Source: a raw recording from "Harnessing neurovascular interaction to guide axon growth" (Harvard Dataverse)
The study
The authors grow microvessels from human brain endothelial cells (hCMEC/D3, unlabelled) and GFP-labelled human brain vascular pericytes in a collagen/hyaluronan hydrogel inside a microfluidic device, and test their barrier function. No neurons or axons are described in this assay.

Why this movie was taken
It is one of many stage positions recorded for the barrier assay, with or without thrombin. This gel is read from the file name as grown without flow (static), with no thrombin named; day 5 per the paper. 4-kDa FITC-dextran is perfused through the gel, outside the vessels; pump rate and perfusion onset are unrecorded. Grey is 488 nm fluorescence: GFP (bright cells) and dextran (diffuse) share one channel, and cells or lumens that exclude dye would look dark. Single confocal plane, 59 frames, 61.1 s apart, 0 to 59.0 min (time 0 is frame 1), 0.82 µm/pixel. Smoothed and shrunk, fixed contrast, gamma 0.7; not registered, so gel or focus drift can move cells or take them out of the plane. Fields from the same device may overlap, and a field need not contain a lumen.

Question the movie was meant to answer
How does dextran fluorescence change over time in the gel and inside any microvessel lumen in this plane?

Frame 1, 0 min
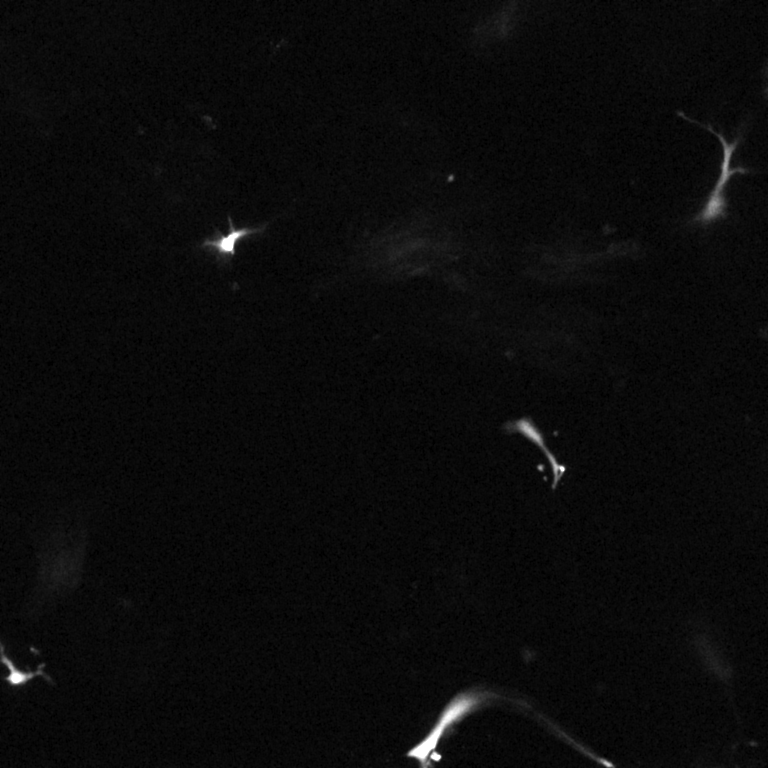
This gel models the wall of a small brain vessel. Unlabelled hCMEC/D3 endothelial cells can assemble into tubes in the collagen/hyaluronan matrix, and GFP-expressing pericytes share that matrix with them. In brain capillaries, endothelial tight junctions restrict passage between cells, while pericytes lie along the outside of the tube and help maintain its barrier. The assay tests this from the outside in: 4-kDa dextran is small enough to spread through the hydrated gel, so a sealed lumen should stay darker than the gel around it, whereas a leaky or open one should fill.

At time 0 the dye has not detectably reached this plane: the gel is near black, and almost all signal is pericyte GFP. The pericytes are sparse and mostly separate, some compact with short branches, others drawn out into long processes, as expected of cells gripping a fibrous matrix. Hazy patches are probably pericytes above or below the plane. Small round bodies beside the central cell could be shed fragments or processes cut in cross-section. The long pericyte arching at the lower edge might follow a vessel wall, but its shape alone cannot show that. With endothelium unlabelled and no dye outside, neither a lumen nor its barrier can be judged yet.

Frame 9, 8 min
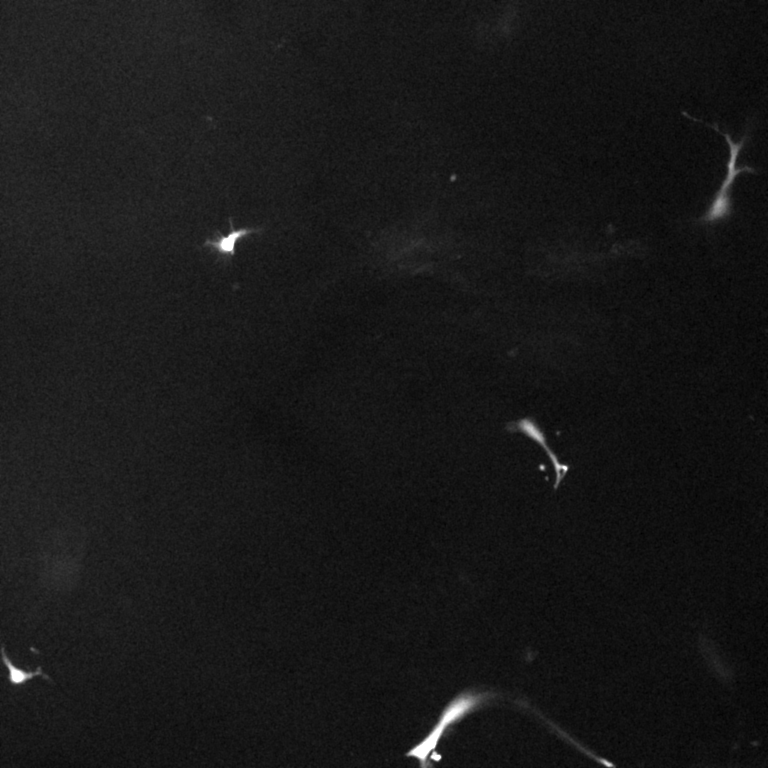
Dextran is now entering this part of the gel, and the gel is strained just as it arrives. By 3 min every pericyte has been carried away from the dye's side, the branched cell by about 10 µm, the compact cell by about 5 µm and the arching one hardly at all. By 8 min the compact cell is back in place and the branched cell has recovered about half. Such unequal, partly reversible displacement fits elastic stretching of a soft matrix, probably as perfusion pressure changes; migration would not carry separate cells together and back within minutes.

The matrix around the compact, short-branched pericyte begins to lighten by about 3 min and keeps rising to 8 min, while the gel near the branched pericyte at the far side stays darker. That broad gradient suggests the dye arrives from the compact cell's side, probably by diffusion through the hydrated collagen/hyaluronan, perhaps helped by slow interstitial flow. The pericytes hold their brightness, so the diffuse rise is dye rather than GFP. The main hazy pericytes also keep their signal and only lose contrast as the gel around them fills.

A faint, poorly bounded darker zone lies between the compact and central pericytes. It could be a space excluding dextran, or simply uneven delivery, so it does not yet establish a lumen.

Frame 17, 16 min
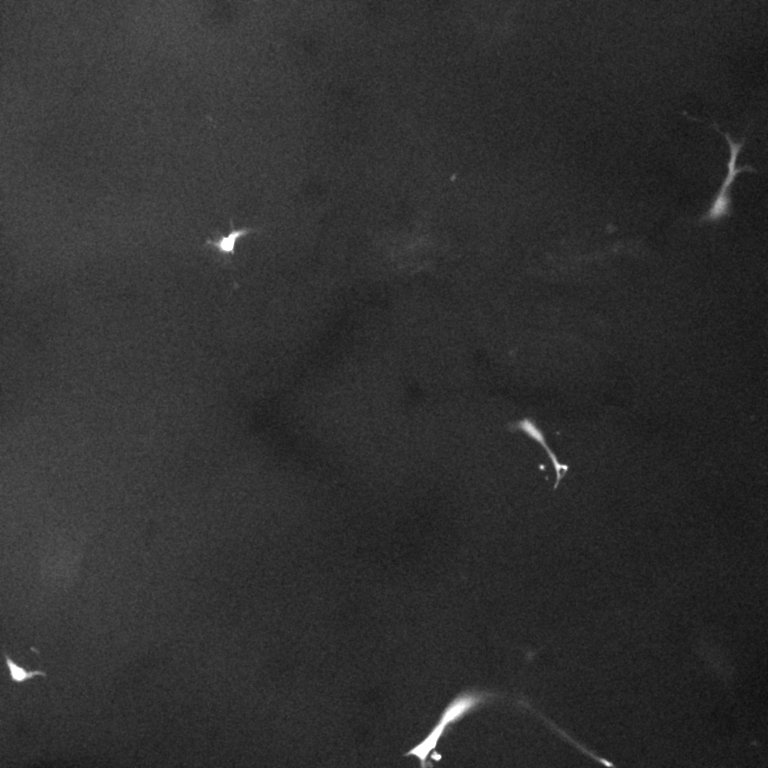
Dextran keeps loading the gel, and its spread now reveals a structure that takes up less of it. The matrix brightens steadily from the compact pericyte's side, and the gel near the branched pericyte rises too but still lags, so the gradient has not yet levelled. Against this rise, the faint dark zone noted earlier sharpens from about 12 min into an angled band, its two arms meeting at a bend, with gel-like signal between them. A fixed, bent shape makes uneven delivery less likely. It is probably unlabelled endothelium, as a cord or a vessel with a dye-poor lumen, and smaller dark patches nearby may be single cells. The band itself also lightens, but that could be dye above and below a blurred structure, so it does not show leakage.

The pericyte at the near lower edge shortens its upward process, possibly by retraction, though a small tilt or focus change could look the same. The others hold their shapes.

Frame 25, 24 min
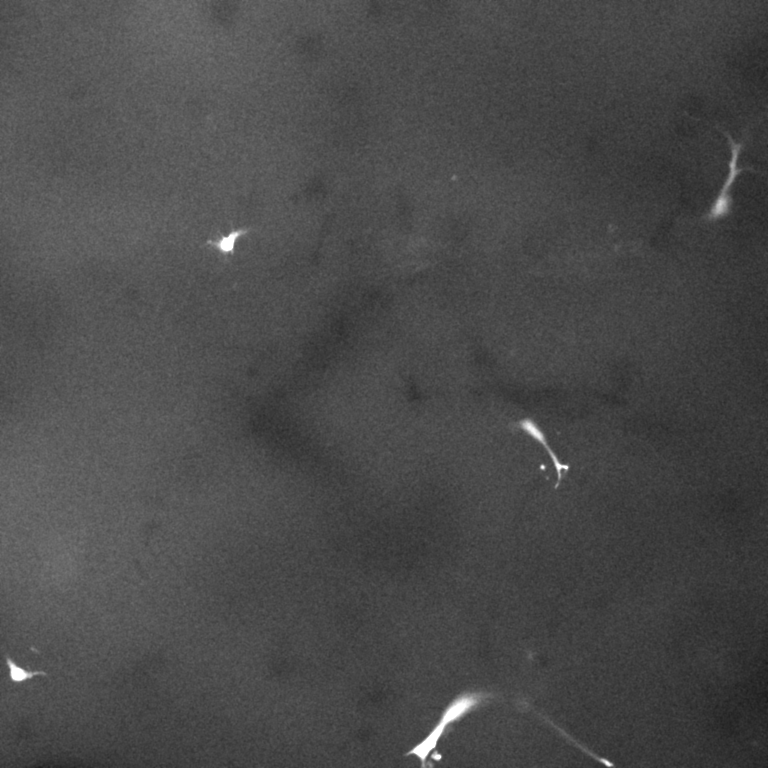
Dextran continues to load the gel, and more cell-like bodies now stand out because they take up little of it. The matrix brightens steadily across the field, and although the gel near the branched pericyte is clearly filling too, it still lags, as expected if the supply keeps coming from the compact pericyte's side.

The bent band keeps its position and shape and stands out more strongly, which supports a real dye-poor structure. Beside the central pericyte, a second, thinner dark body with short side projections becomes distinct. It is probably one or more elongated unlabelled endothelial cells, perhaps a thin cord, since cytoplasm behind an intact membrane also excludes dextran. Neither structure shows a separate wall and lumen, so exclusion alone does not demonstrate a sealed vessel. The band lightens along with the gel, without a local entry point.

The pericyte bodies hold their shapes. The branched cell's finest processes fade, probably from slight defocus and the brighter background rather than retraction.

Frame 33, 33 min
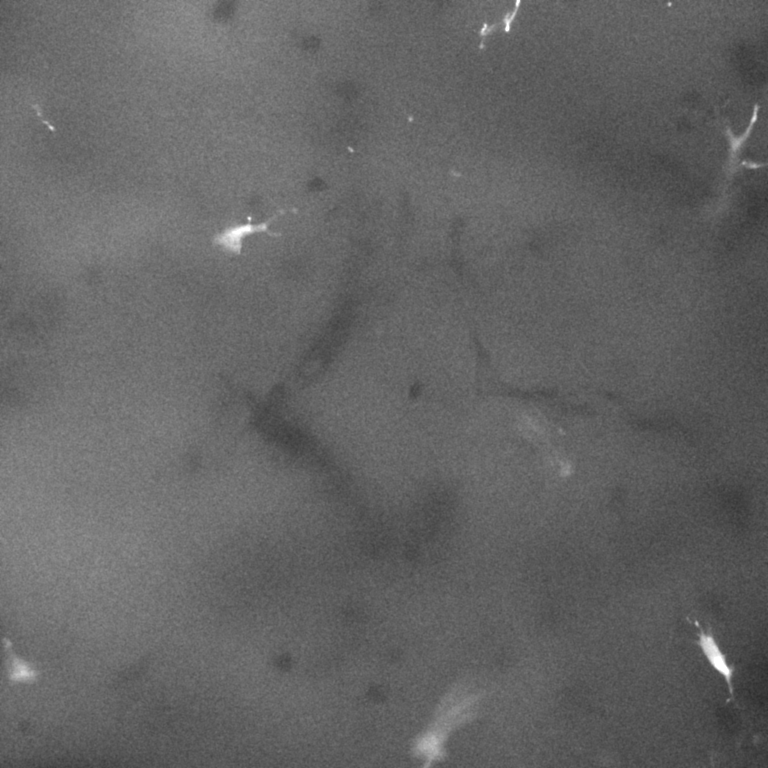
The cells have not rearranged. The gel has shifted relative to the focal plane, starting at about 27 min and mostly within the minute to 28.5 min, exposing another depth of the same network. The central and arching pericytes blur together while a spindle-shaped pericyte and several fine processes appear elsewhere, far too abruptly and widely for migration or new GFP expression. The compact pericyte now shows a long forked process, so its earlier short-branched shape was only a partial slice. Its upward spike is reduced to a separate dot, as expected when a process is cut across.

The bent dark band persists at this depth with sharper, narrower arms, which supports a three-dimensional endothelial cord or vessel. The thinner dark body resolves into a slender strand with an upward branch, probably elongated endothelial cells joined or sprouting. A small paler patch in the band's upper arm is present as soon as the new depth comes into view and is already nearly as bright as the gel. It could be gel between cells or a dye-containing space; no continuous wall and lumen is evident along the arm.

Dextran keeps loading after the shift at least as fast as before it, and remains strongest on the supply side. The change of depth adds only a small step to the gel signal, but it shows the band at a different level, so its brightness before and after cannot be used to judge leakage.

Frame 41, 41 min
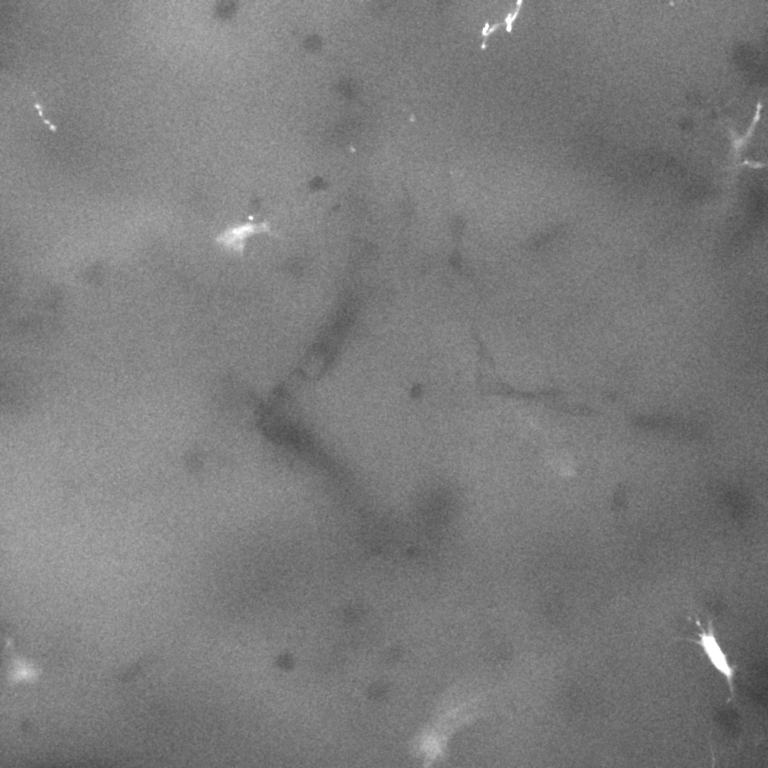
Dextran is still accumulating, and the far side is now filling as fast as the supply side, so the difference between them narrows. The matrix around the spindle-shaped pericyte lightens steadily rather than in a step, although that edge remains darkest.

The dye-poor network keeps its layout. In the band's upper arm, the paler patch has a dark outline and holds at about 90% of the brightness of the surrounding gel, with a smaller pale spot between it and the bend. It rises in step with the gel and does not spread along the arm, so it shows no dye front entering a lumen. It is probably a dextran-containing pocket between or within endothelial cells, roughly 10 to 15 µm across, perhaps matrix enclosed by them. The darkest part of the band stays at about 56% of the gel, so it is not catching up either, and isolated dark bodies, probably single cells, hold a similarly steady fraction.

The slender strand weakens slightly while a small dark body above its upward branch becomes more distinct. Slow focal drift best explains this and the pericyte changes: the central cell and the compact cell's fork fade while the spindle-shaped cell's fine processes sharpen. No migration or retraction is established.

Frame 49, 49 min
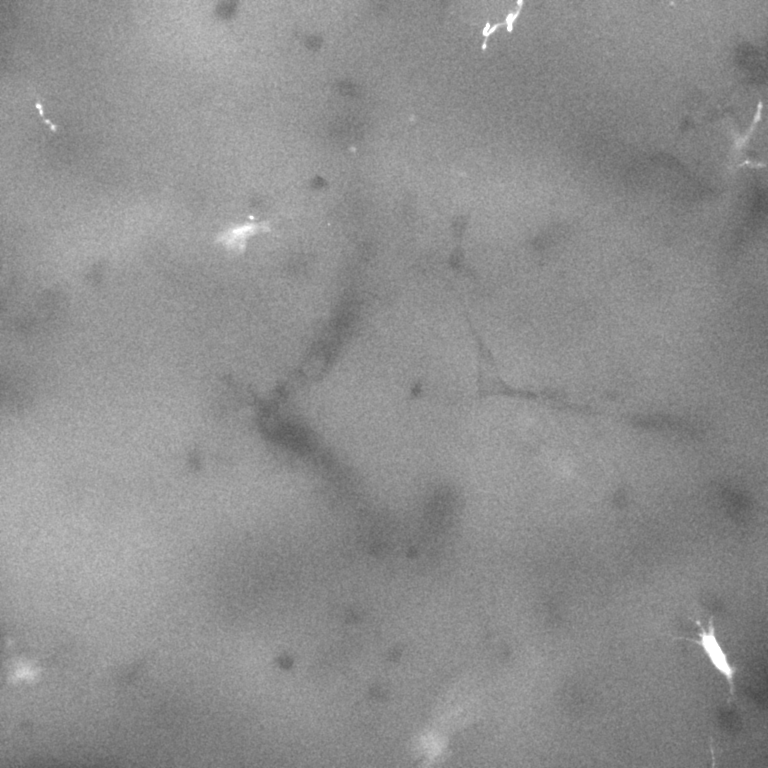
Dextran continues to build up throughout the gel. Loading has begun to ease on the supply side and now runs slightly faster around the far-side strand and spindle-shaped pericyte, so the gradient keeps shrinking but has not gone. The edge beyond that pericyte remains darkest, partly because an out-of-focus dye-poor body lies there and perhaps because illumination falls off toward the edge.

The bent band keeps its layout and stays darker than the gel. Its paler pocket keeps its outline, its place and its brightness relative to the gel, and does not spread along the arm, so it behaves as a stable structure rather than a lumen being filled. The rest of the band also lightens, but only in proportion to the gel, as expected from dye above and below dye-excluding cells. A slow leak into a dye-poor lumen should instead have brought it closer to the gel; without a resolved wall, barrier function is still undetermined.

The slender strand's upward branch can be traced toward the small dark body above, as it could soon after the focal shift, and its other end nearly meets the neighbouring dark segment. These are probably elongated endothelial cells in one thin network. Slow focal drift could reveal such links, so new sprouting is not established. The pericytes hold their positions, while the central one fades further, consistent with that drift.

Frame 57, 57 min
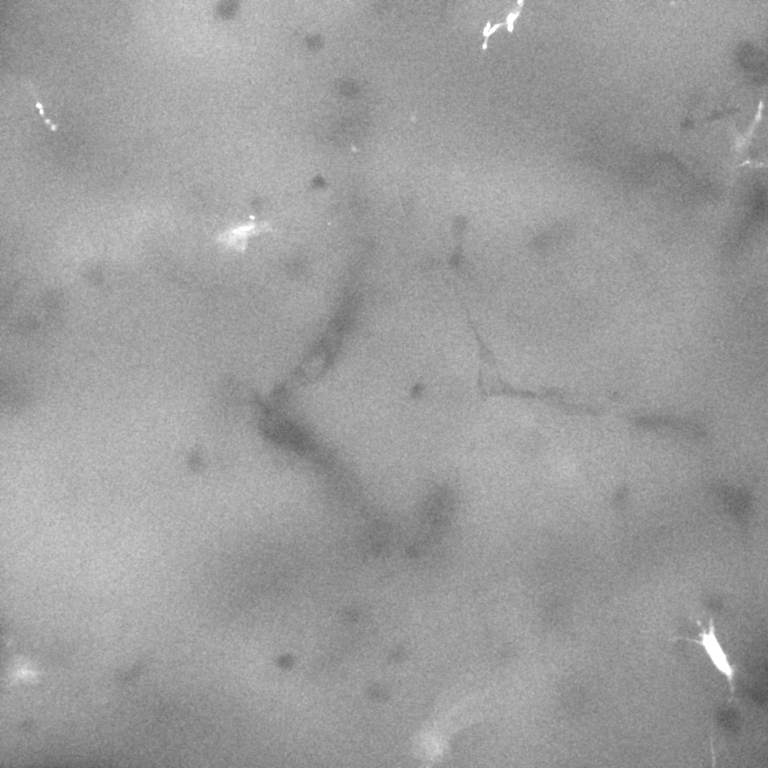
Dextran is still accumulating and has not equilibrated: the gel around the strand and spindle-shaped pericyte gains a further 16 to 19% in these eight minutes, faster than the supply side, which is levelling off sooner. The far side has therefore nearly caught up, although the edge beyond the spindle-shaped pericyte stays darkest.

The endothelial-like network keeps its layout. The pale pocket in the bent band's upper arm and the smaller pale spot toward the bend persist unchanged, still at a constant fraction of the rising gel signal. Because the pocket is nearly as bright as the gel, it is not a dye-free lumen. It could be enclosed matrix, or a short cut through a space that dextran had already reached, and its filling was not seen. The rest of the band remains darker without a resolved wall: across either arm the signal dips once, with no paler core between two dark edges as there is at the pocket. Its barrier is therefore still untested.

The strand and neighbouring segment remain separated by a small gap, so no joining is established. The pericytes hold their positions, and the spindle-shaped cell keeps its fine processes, with no sign of retraction.

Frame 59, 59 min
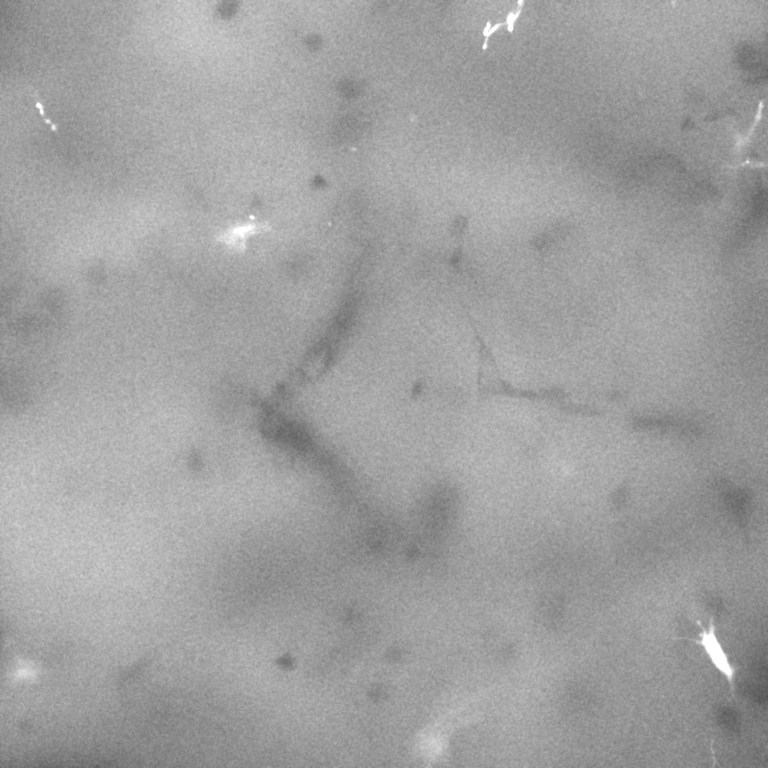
The gel continues to load even in these last two minutes, gaining about 3% near the supply side and 4 to 5% at the far side, so the dye is still not at equilibrium. The bent band's pale pocket keeps its outline and its brightness relative to the gel. The strand and its neighbouring segment stay separated, and the pericytes show no migration or retraction.

Across the hour, dextran loaded the gel from one side. Loading began slowly, speeded up to its fastest at roughly 30 to 40 min, then eased, first on the supply side, while the far side caught up from about two fifths of the supply side's signal at 8 min to nearly nine tenths. The remaining dark edge need not all be missing dye, since uneven illumination and an out-of-focus dye-poor body also contribute there. The dye-poor network is probably endothelial. From 33 to 59 min its darkest part stayed at about 56% of the gel signal, as steady as isolated dark bodies, so it shows no progressive filling. Without a resolved wall and lumen, its darkness could come from intact cell bodies as easily as from a sealed vessel, so this field shows dye delivery and exclusion but cannot measure barrier function.

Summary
In this gel, GFP pericytes and unlabelled cells, probably hCMEC/D3 endothelium, share a matrix that 4-kDa dextran can permeate. Cells with intact membranes exclude the dye, so they appear only once the gel around them has loaded. At 0 min only pericytes are visible. In the first 3 min the gel is stretched away from the dye's side, by up to about 10 µm at the branched pericyte, and then partly recoils. Dextran begins to lighten the gel by about 3 min, first near the compact pericyte, and a bent dye-poor band is distinct by 16 min. A thinner strand is clear by 24 min. Between about 27 and 28.5 min the gel shifts relative to the focal plane. At the new depth the band is sharper, the strand is branched, and a spindle-shaped pericyte and fine processes come into view. Loading is fastest at roughly 30 to 40 min, then eases but continues to 59 min, with the far side catching up. The network keeps its layout throughout, and neither cell migration nor sprouting is established. Pale pockets in the band's upper arm persist unchanged from 28.5 min to the end, rising in step with the gel.

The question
The movie answers this partly. For the gel the answer is clear: dextran fluorescence rises from near black at 0 min, slowly at first, then faster to about 40 min, then more slowly, and is still rising at 59 min. The signal on the far side climbs from about 40% of that on the supply side at 8 min to about 86% at the end; part of the remaining unevenness could be illumination or out-of-focus cells. The focal shift adds only a small step to the gel signal but changes which slice of the band is seen. For a lumen there is no answer. From 33 to 59 min the band's darkest part stays at about 56% of the gel, so it lightens in proportion and does not catch up. That is how solid, dye-excluding cells blurred with dye above and below would behave, and isolated dark bodies do the same. Across the arms no paler core lies between two walls, so neither a tight barrier nor leakage is shown.

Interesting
The pale, nearly gel-bright pockets in the band's upper arm (28.5 to 59 min) could be enclosed matrix, or early lumen spaces open to the gel. In other collagen gels, endothelial cells build lumens by fusing pinocytic vacuoles into an apical surface (PMC7307772), but a vacuole sealed before perfusion should have stayed dark. I have low confidence in any of these. Z-stacks with a membrane dye and a collagen label would separate them.

The GFP pericytes do not visibly line the dye-poor band in this plane, though one out-of-focus pericyte lies close to the end of its upper arm before the shift, and several rounded dark bodies lie apart from it. Pericyte recruitment and endothelial assembly might be incomplete in this static gel. Confidence is low to moderate, since contacts may lie at other depths. Staining for CD31 and basement membrane in three dimensions, compared with flow-grown gels, would test this.

Some thin pericyte processes look beaded from 28.5 min, and small round bodies sit beside the central pericyte at 0 min. These could be varicosities, fragmenting processes, or cross-sections of winding ones. At the focal shift a spike on the compact pericyte turns into an isolated dot, which shows that cross-sections can produce such dots, and the beads keep their places afterwards, so fragmentation during the movie is not seen. Fast z-stacks with a viability dye, with and without illumination, would test for injury.

